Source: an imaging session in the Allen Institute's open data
# Inhibitory neurons of visual cortex follow small fidgets and keep signalling a motionless grating

For seven minutes this mouse was offered a drop of water each time the pattern on a screen changed, and it hardly licked. It ran, sat still, and ran again. Then, after the 55th drop, it began to lick steadily and almost gave up running. The same inhibitory neurons of primary visual cortex were therefore seen in a resting, a running and a drinking animal within a quarter of an hour.

Starting to drink barely altered their response to the change on the screen. Two other things stood out. Shuffling in place took their activity much of the way to its running level. And beneath that shared signal, half of the cells went on reporting which motionless pattern was on the screen, seconds after it had appeared. Many even separated two patterns whose stripes had the same orientation, and their preferences formed a rough map across the imaged patch.

## The cells and the experiment

Cortical inhibitory neurons come in several families. Parvalbumin cells inhibit the cell bodies of excitatory neurons, and somatostatin cells inhibit their dendrites. VIP cells mainly inhibit other inhibitory cells, and neurogliaform cells spread slow inhibition through layer 1. In this mouse, a 107-day-old female, the calcium indicator jGCaMP8s was targeted to all of them. The recording shows the inhibitory population as a whole and cannot name any cell's family.

Eight planes, 34 to 314 µm deep, were imaged about 11 times a second in a column 400 µm wide, covering roughly layers 1 to 3. They held 456 cell bodies, counting cells seen in two planes only once. Activity is given as a percentage change from each cell's fluorescence during quiet rest.

The session was the first stage of training for a change-detection task, in which a static, full-screen grating switches orientation and water arrives whatever the mouse does (Garrett et al., 2020, eLife). Here the grating turned by a right angle 119 times, every 6 to 12 seconds, among angles of 0°, 90°, 180° and 270°. Water followed about 0.1 seconds later. The head-fixed mouse stood on a freely turning wheel.

The mouse made 48 licks in the first 6.9 minutes and 1,593 afterwards. I call these periods the first and second half. In the second, licking rose from 2.4 to 4.6 licks per second after a change. This need not mean that the mouse had learned anything visual, since the drop itself was a cue. Nor need the abrupt start be a discovery, because technicians use this stage to position the spout.

## Small movements are enough to recruit most of the population

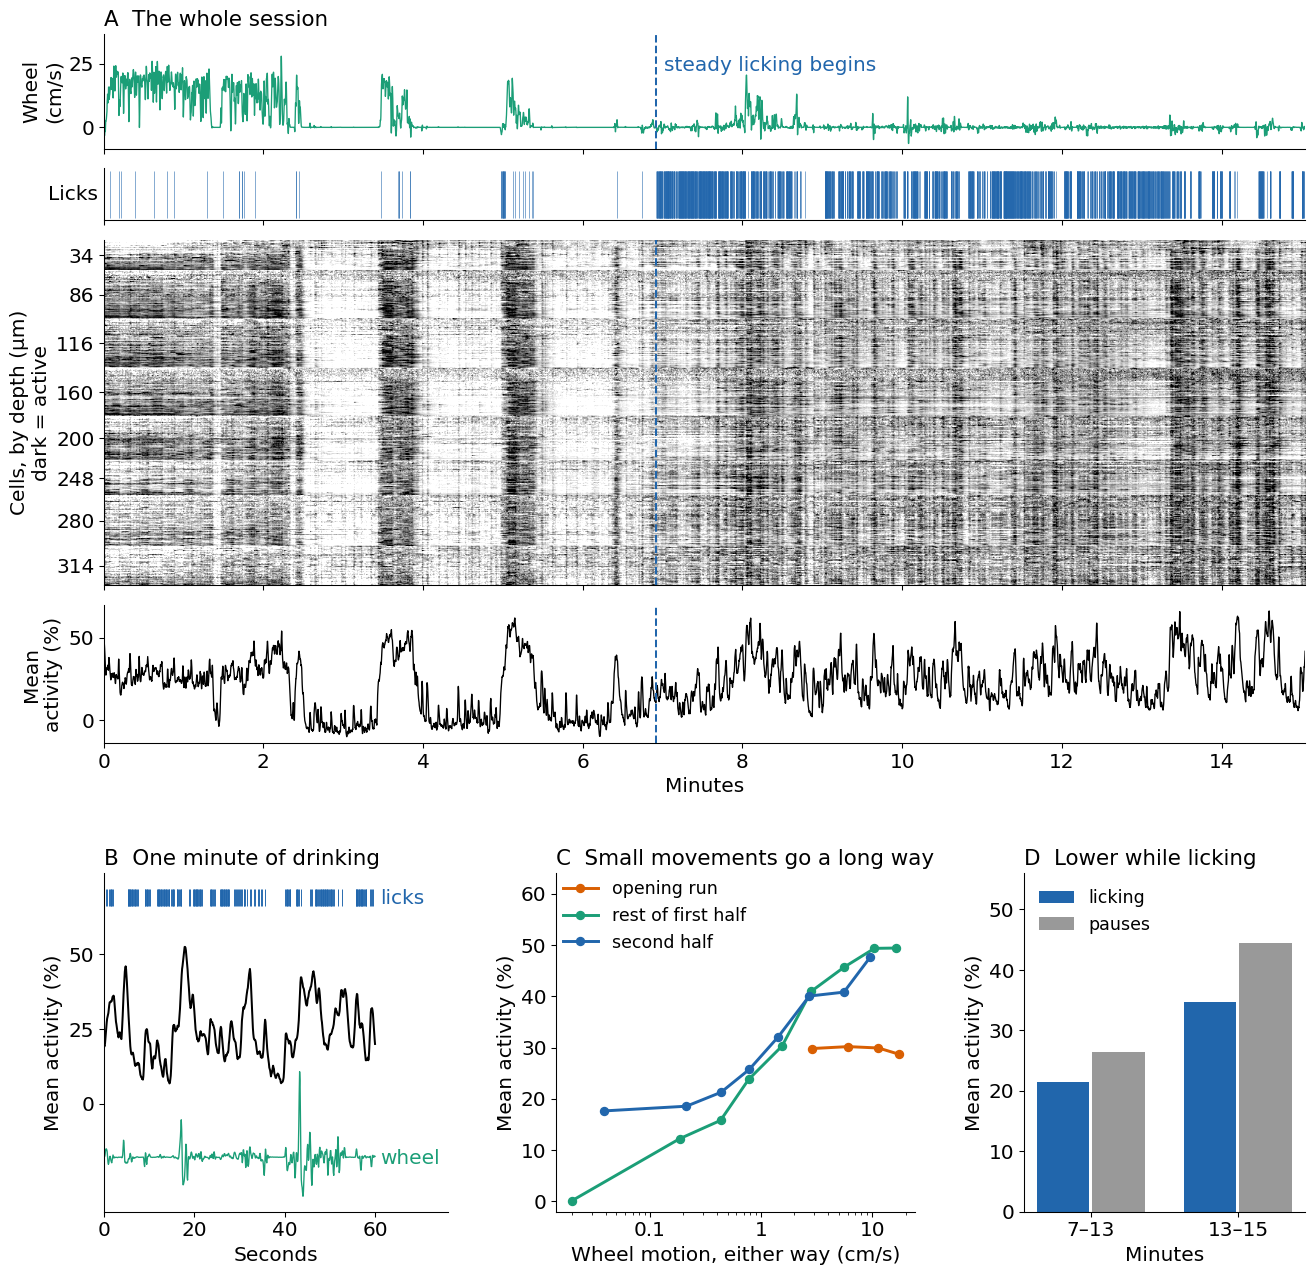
Running raised activity in 355 of the 456 cells (78%) and lowered it in only 10, no more than chance would give. The median cell brightened by 25%, and 25 cells more than doubled their fluorescence. Each cell had its own characteristic response: the ranking of cells repeated across three separate bouts, with correlations of 0.82 to 0.85. The overall size varied more. The long opening run held mean activity 29% above rest, whereas the two short runs that followed reached 49%, although they were slower. That running excites several inhibitory families is well established (Pakan et al., 2016, eLife).

The second half showed how little movement is needed. The mouse now mostly rocked the wheel back and forth, and the population surged with these fidgets (panel B). During the stronger fidgets the wheel moved at about 2 cm/s and went almost nowhere, yet mean activity stood about 40% above rest. A brief run in the same half gave 47%. Both figures include a raised floor, since even still moments in the second half sat 18% above the earlier rest, through either arousal or drift. Above that floor, 404 cells (89%) rose with wheel motion and one fell. The cells most excited by running tended to be those most excited by fidgets (rank correlation 0.59).

Outside the opening run, activity climbed steeply over the first few centimetres per second and levelled off near 10 cm/s (panel C). Over the whole session, wheel motion in either direction, with slow movements weighted most, predicted about half of the variance in mean activity in held-out stretches. Forward speed predicted at most 14%, and the gratings 1%.

Movement of the brain under the microscope is an unlikely explanation, because it should dim some cells as it brightens others. Contamination from the surrounding mesh of processes, the neuropil, is also insufficient. With all of that signal subtracted, 90% of cells were still brighter during fidgets.

The probable source is a broadcast signal of arousal. Acetylcholine and noradrenaline axons across the cortex become active with whisking as well as locomotion (Collins et al., 2023, eLife). In visual cortex, the acetylcholine input reports locomotion in an all-or-none way, although stimulating it alone did not drive local neurons (Yogesh and Keller, 2024, eLife). An input with that profile could explain a response that needs little movement and then saturates. Neither transmitter was measured here.

## Steady licking adds nothing, and may lower activity

Licking is vigorous movement too, but it did not raise activity. The population stood 22% above rest during steady licking and 24% in the pauses, when the wheel was usually still. At similar levels of wheel motion, activity was lower during licking: by 5 percentage points for most of the second half, and by 10 in the last two minutes, when licking waned and overall activity rose (panel D). Allowing for wheel motion and slow drift, 174 cells (38%) were less active with licking and only a chance-level 10 were more active. The cells most excited by running tended to fall furthest (rank correlation about −0.5).

When a bout of licking began well after a change, activity rose by 7 percentage points, averaged over 25 bouts, but an accompanying jolt of the wheel could account for most of that. Licking may itself shake the wheel, so equal wheel motion need not mean equal restlessness. My guess is that the shared signal marks restlessness, and subsides once the animal settles into a rhythmic act such as drinking.

## A change brings a burst and a dip, with or without drinking

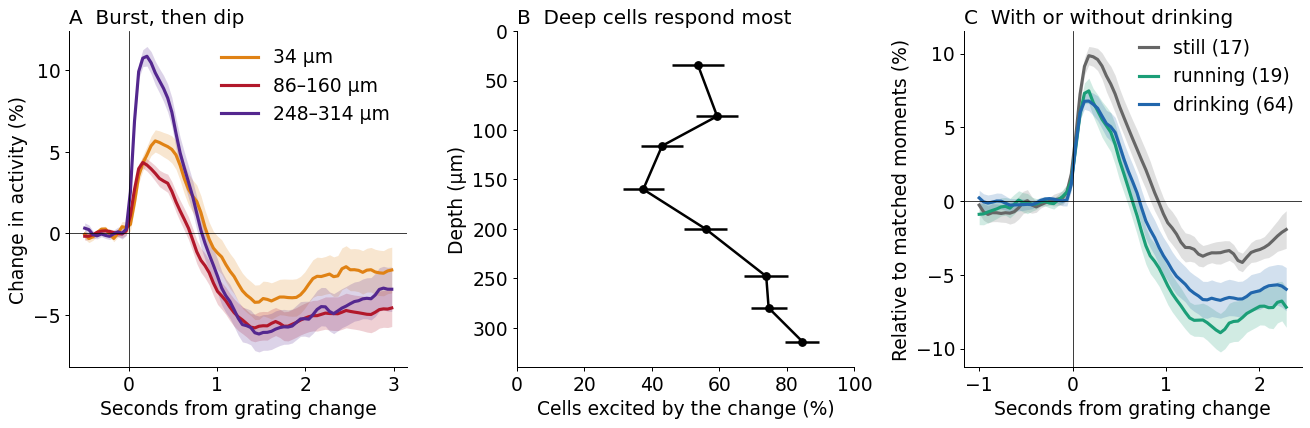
On average, a change of grating excited 276 cells (61%) and suppressed 11. Mean activity peaked after about 0.2 seconds, returned to its starting level by 0.8 seconds, and undershot to a minimum at 1.5 seconds.

The burst was strongest in the deepest planes. At 248 to 314 µm, 79% of cells were excited, and the median response over the first half second was 7.5%. At 86 to 160 µm the figures were 48% and 2.1%. Full subtraction of the neuropil lowered both fractions but kept the gap, at 58% against 34%. The shallowest cells, in layer 1, peaked about 0.1 seconds later than the rest. The deep cells lie nearest to layer 4, where thalamic input arrives, and probably include more parvalbumin cells. Either would favour a strong, prompt response.

In the drinking mouse the dip coincides with licking, and it would be easy to call it a reward response. The first half argues against that. Relative to moments with similar preceding activity and behaviour but no change, the dip was about 8% in the running mouse and 6% in the drinking mouse (panel C, with numbers of changes in brackets). The burst was 6% in both. When the mouse stayed still throughout, the burst was larger, at 9%, and the dip only about half as deep, at 3.5%. Allowing for prior activity and movement, fewer than a dozen cells altered their response once the mouse was drinking.

Reward excites most VIP cells across the cortex in mice learning an auditory discrimination (Szadai et al., 2022, eLife). No comparable wave appeared here when the free drops began to be consumed, although water pooled on the spout may have blunted the effect of each drop. The mouse reacted to changes even before it drank: when running, it slowed from 15 to 9 cm/s within a second. Since the burst and dip also occurred without movement, they are probably largely visual. A new pattern drives the circuit, and the inhibition it recruits may then withdraw excitation from the inhibitory cells themselves. A contribution from the sound of the water valve cannot be excluded.

## Half of the cells keep reporting a grating that does not move

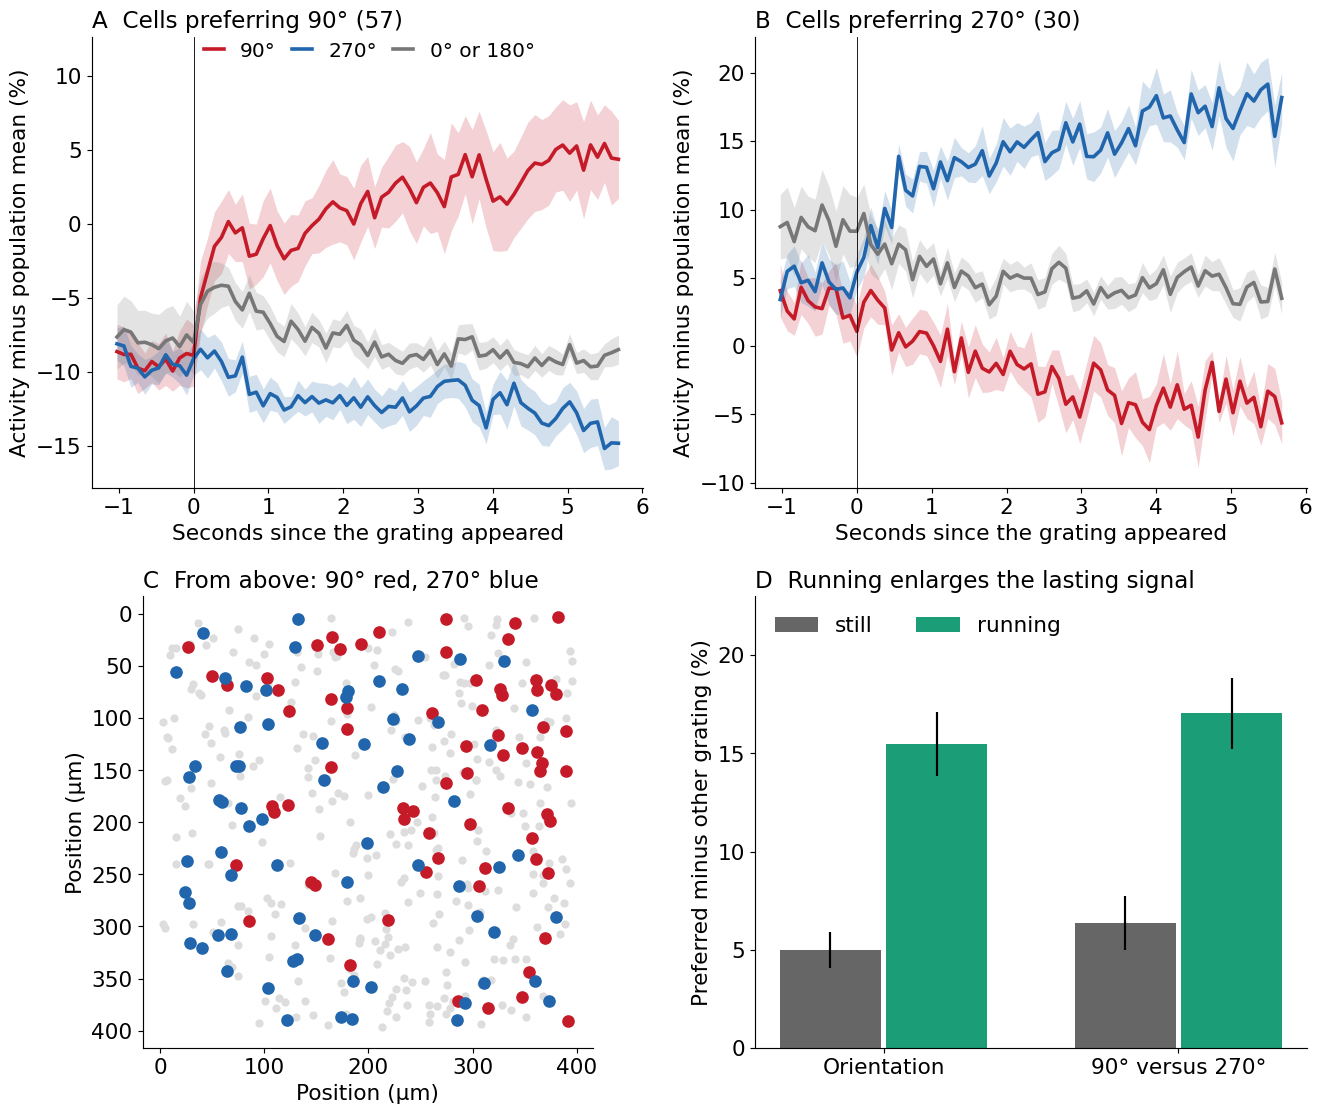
Averaged over all cells, activity seconds after a change said almost nothing about the grating. Individual cells said a great deal. Between 2 and 5.5 seconds after the change, 142 cells (31%) distinguished the two orientations, with 77 favouring one and 65 the other.

More surprisingly, 143 cells distinguished 90° from 270°, although those two gratings have parallel stripes. They split evenly, 72 to 71, and the median difference was 15% of resting fluorescence. Shuffling the gratings' labels typically yielded no such cells, and rarely more than a dozen. In all, 234 cells (51%) carried one distinction or both. Selectivity for 90° against 270° was commonest in the deep planes, at 44% of cells against 21% at 86 to 160 µm.

These preferences outlasted the change in behaviour. Of 87 cells that separated 90° from 270° in the first half, 78 leaned the same way in the second. Panels A and B show the second-half responses of all 87. On held-out presentations, the population identified the orientation 119 times out of 119, and told 90° from 270° 59 times out of 59. Movement, licking and overall activity together managed 35 of 59, within the range of chance.

The signal showed no sign of fading. The gap between the preferred grating and its parallel twin grew from 11% late in the first second to 22% after five seconds. That growth need not mean rising firing rates. The gap also took seconds to vanish after the grating had gone, so slow accumulation and clearance of calcium could explain both. The safe conclusion is that the selective activity persists while the grating is shown.

What differs between 90° and 270°? Turning a grating through half a circle keeps its orientation but can exchange its light and dark stripes. The displayed images were not available, so this is an inference. If it is right, many inhibitory cells signal where light and dark lie, as well as how the edges are tilted. Inhibitory cells, parvalbumin cells especially, are known for broad tuning, though neighbours can differ considerably (Znamenskiy et al., 2024, Neuron). Here the differences were enough to identify a stationary pattern long after its onset.

## Preference between the parallel gratings shifts across the cortex

Cells preferring 90° and 270° were mixed, but unevenly (panel C). In one third of the field, 12 of 47 selective cells preferred 90°. In the middle third 22 of 43 did, and in the far third 38 of 53. The majority thus reversed over about 250 µm. The correlation between position and preference was modest, at 0.34, but shuffled gratings matched it only about once in 100 tries. The slope pointed the same way, within 4°, in the two halves of the session, and similarly in shallow and deep planes. The field was brighter on the 90° side, and allowing for that left a correlation of 0.25. Orientation preference showed no clear slope (0.10).

The neuropil carried the same map more smoothly (0.70). It did not simply lend the map to the cell bodies, whose slope survived its full subtraction (0.30). The likely cause is the map of visual space. Cells on opposite sides of the field look at slightly different parts of the screen, so one side may face a dark stripe while the other faces a light one. Scatter in the position and light–dark preference of individual receptive fields would supply the local mixing.

One result does not fit neatly. Only 11 cells separated the other parallel pair, 0° and 180°, and the population told them apart on just 46 of 60 presentations. By the usual convention these are the vertical gratings. Head-fixed mice move their eyes mainly sideways (Meyer et al., 2020, Current Biology), which would shift vertical stripes across receptive fields while leaving horizontal ones in place. Against that guess, the pair was hardly easier to tell apart when the mouse was still (11 of 14) than when it ran (7 of 10). The stripes may simply have fallen less favourably on this patch of cortex.

## Running enlarges the lasting signal but not the burst

Running did more than add a constant to each cell. In cells identified as selective during the second half, the lasting difference between orientations in the first half was 5% at rest and 15% during running, mostly the opening run (panel D). It grew in 84 of 107 cells. The difference between 90° and 270° grew from 6% to 17%, though that rests on only 12 still and 10 running presentations. Fidgeting acted in the same direction. In the drinking mouse, the orientation signal was 8% during calmer presentations and 14% during more restless ones.

The burst at the change shrank instead. Measured from the level just before the change, it was 9.8% at rest and 6.0% during running.

A sudden change thus reaches these cells in any state, whereas the signal of an unchanging scene grows when the animal is active. Even at rest, though, the population identified the orientation on 28 of 29 presentations. Arousal may lift cells far enough above threshold for weak, steady input to matter more. Movement may also jiggle the eyes and refresh the retinal image. The indicator's nonlinearity could exaggerate the effect, so the roughly threefold gain applies to fluorescence and may not hold for spikes.

## A shallow group acts together across the whole field

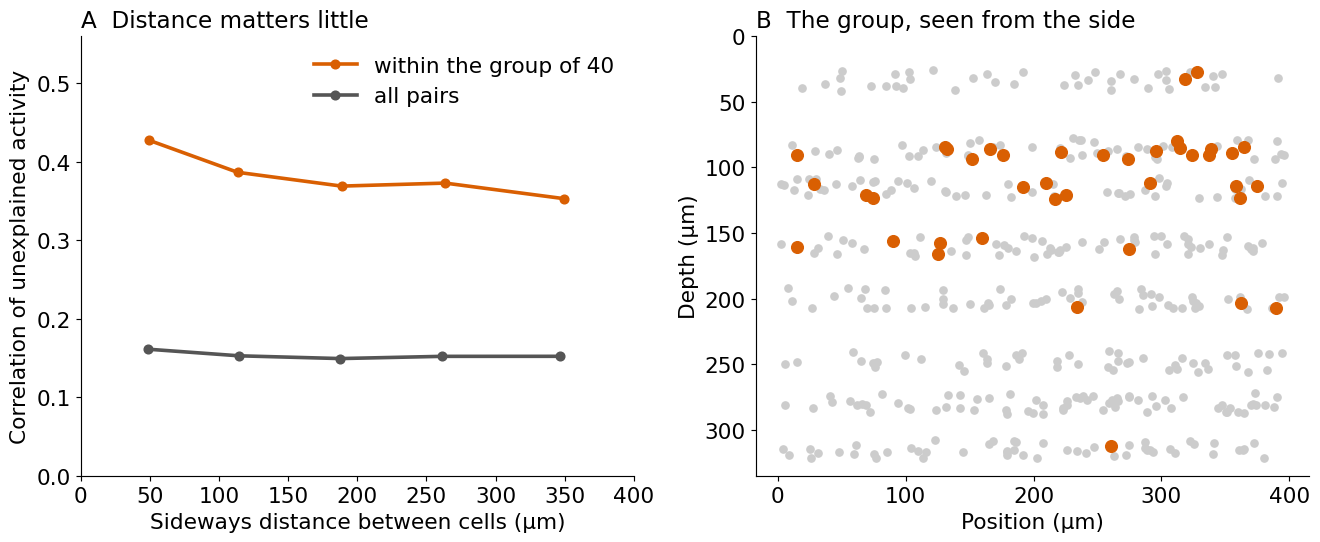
A single shared fluctuation accounted for 36% of the cells' moment-to-moment variance, and 98% of cells followed it in the same direction. Even the activity left unexplained by gratings, wheel and licking was correlated, and sideways distance hardly mattered. Cells in different planes correlated at 0.16 when less than 75 µm apart and 0.15 when more than 300 µm apart, or about 0.1 at both distances with the neuropil fully subtracted. Depth mattered a little more, with correlations falling from 0.16 between neighbouring planes to 0.12 across more than 200 µm.

The population did not divide cleanly into classes, but one group was especially reproducible. Forty cells that fluctuated together in the first half still did so in the second, correlating at 0.37. Pairs in general reached 0.15, and other cells tied equally closely to the shared fluctuation about 0.25. A search of the second half alone recovered 31 of the same cells. Thirty-four of the 40 lay 86 to 160 µm deep, yet they were scattered across the full width of the field. Members more than 300 µm apart still correlated at 0.35, too far for shared stray light to be a likely cause.

Running raised the group's median cell by 39 to 60%, depending on which half defined the group, against 23% for other cells. Its visual burst was small, as in shallow cells generally. Shallow position and strong recruitment by running suggest VIP cells, but that identity is a guess, and a second, less stable set of shallow cells fitted the description as well. Molecularly defined inhibitory subtypes are known to correlate most strongly with their own kind and to differ in how they follow arousal (Bugeon et al., 2022, Nature). A shared long-range input to one subtype would produce this kind of thin, wide sheet of coordinated cells.

## What this session suggests

In this one mouse, at the very start of training, the activity of inhibitory neurons in visual cortex had a widely shared part and a cell-specific part. The overall level followed the body, rising with slight movements but not with steady drinking. The pattern across cells followed the screen, persisted for seconds, and became more distinct when the animal moved. The start of drinking left the response to a change nearly untouched. Excitatory neurons were not recorded, so whether this patterned inhibition cancels an unchanging scene or sharpens it remains open.

